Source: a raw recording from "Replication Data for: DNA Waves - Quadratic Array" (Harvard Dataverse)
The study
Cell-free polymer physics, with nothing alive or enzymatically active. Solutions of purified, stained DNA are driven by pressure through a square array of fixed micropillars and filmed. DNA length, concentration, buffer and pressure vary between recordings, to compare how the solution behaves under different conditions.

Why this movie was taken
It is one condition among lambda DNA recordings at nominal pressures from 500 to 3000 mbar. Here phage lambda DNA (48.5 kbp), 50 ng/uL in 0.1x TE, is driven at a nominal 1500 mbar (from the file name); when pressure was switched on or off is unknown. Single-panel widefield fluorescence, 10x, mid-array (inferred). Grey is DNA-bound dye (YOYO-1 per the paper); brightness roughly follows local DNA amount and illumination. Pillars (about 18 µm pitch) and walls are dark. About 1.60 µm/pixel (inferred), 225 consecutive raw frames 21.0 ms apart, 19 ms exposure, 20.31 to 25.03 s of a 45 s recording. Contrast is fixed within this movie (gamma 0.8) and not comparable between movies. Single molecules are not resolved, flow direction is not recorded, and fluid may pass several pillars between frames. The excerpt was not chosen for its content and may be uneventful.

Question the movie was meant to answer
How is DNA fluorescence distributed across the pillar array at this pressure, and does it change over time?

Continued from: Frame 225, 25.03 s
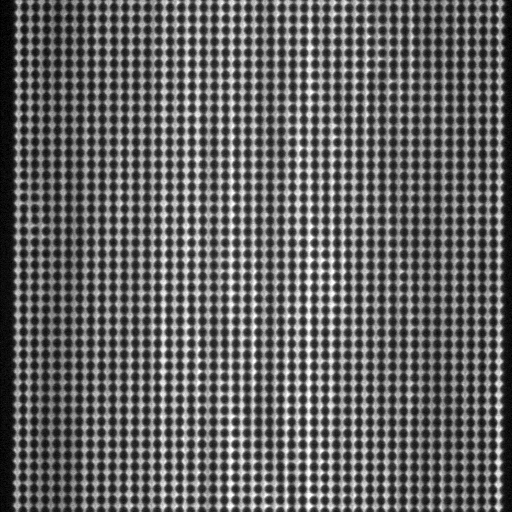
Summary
This is a physical system: stained 48.5 kbp lambda DNA is driven through micropillars, where repeated constrictions can stretch chains that then recoil and store elastic stress. Throughout the excerpt, DNA filled the array from wall to wall and moved in irregular strands along the lanes. The strand pattern travelled toward the upper end at about 12 pillars per frame, roughly 10 mm/s, in every interval, so the field was swept out in about 80 ms. Most lane changes, such as the outer right-hand strand that entered below at 23.43 s and reached the upper part by 23.49 s, are unequal parcels passing through. A lane four or five right of the midline was richest in about 70% of frames, while lanes just right of the midline stayed poor. Gaps between successive pillars behaved differently: they filled in slanted bands, one lane right per three pillars downward, that stayed nearly still for 0.1 to 0.4 s, as at 21.11 to 21.38 s. At 23.89 s one such line filled within a frame and stayed filled to 25.03 s. Trapped vortices and elastic stress probably cause the bands, as in published arrays [PMC10603618, PMC10893274], but the movie resolves neither.

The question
The movie answers mostly. DNA is distributed unevenly: streamwise strands in a central group of lanes, dimmer flanks, and about half the brightness between successive pillars. The average lane pattern is stable, with little change between the two halves of the excerpt. Around it, strands change within about 0.1 s and keep no detectable memory beyond that, with no periodic wave. The two departures from simple sweeping are the slanted bands of filled gaps and the lasting fill at 23.89 s. Pattern direction and speed are established, although no tracer reports fluid velocity itself. Brightness is not calibrated, so the centre-to-flank gradient may be partly illumination. In companion recordings the pattern speed rises with pressure, about 5, 9 and 15 to 16 pillars per frame at 500, 1000 and 2000 mbar; slanted gap bands are absent at 500, weaker at 1000 and similar at 2000 mbar. One recording per pressure cannot fix an onset.

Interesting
1. Filled gaps line up in slanted bands that barely move while lane DNA streams past (21.15, 21.64, 21.91 s). All strong ones here lean the same way; at 3000 mbar a companion recording shows the mirror lean. In other arrays with round pillars, waves of both orientations occur [PMC10603618]. Location and lean are clear; that these are fragments of elastic waves is probable. Higher magnification, faster imaging, and a viscosity-matched solution with little elasticity would test it.

2. A line of gaps near the upper right end brightened 30 to 70% within one frame at 23.89 s and stayed so, with neighbouring lanes unchanged. A few gaps near the left wall were rich throughout. Both are certain; snagged DNA, debris, a pillar defect or a stable flow state could explain them. Flushing with buffer and imaging the pillars closely would distinguish these.

3. The favoured lane's lead is no more frequent than its higher average predicts, so its returns need no elastic memory. The same lane, or its neighbour, is above its surroundings in the other recordings too, which suggests steady upstream supply or pillar geometry. Reversing the flow and filming the inlet would separate these.

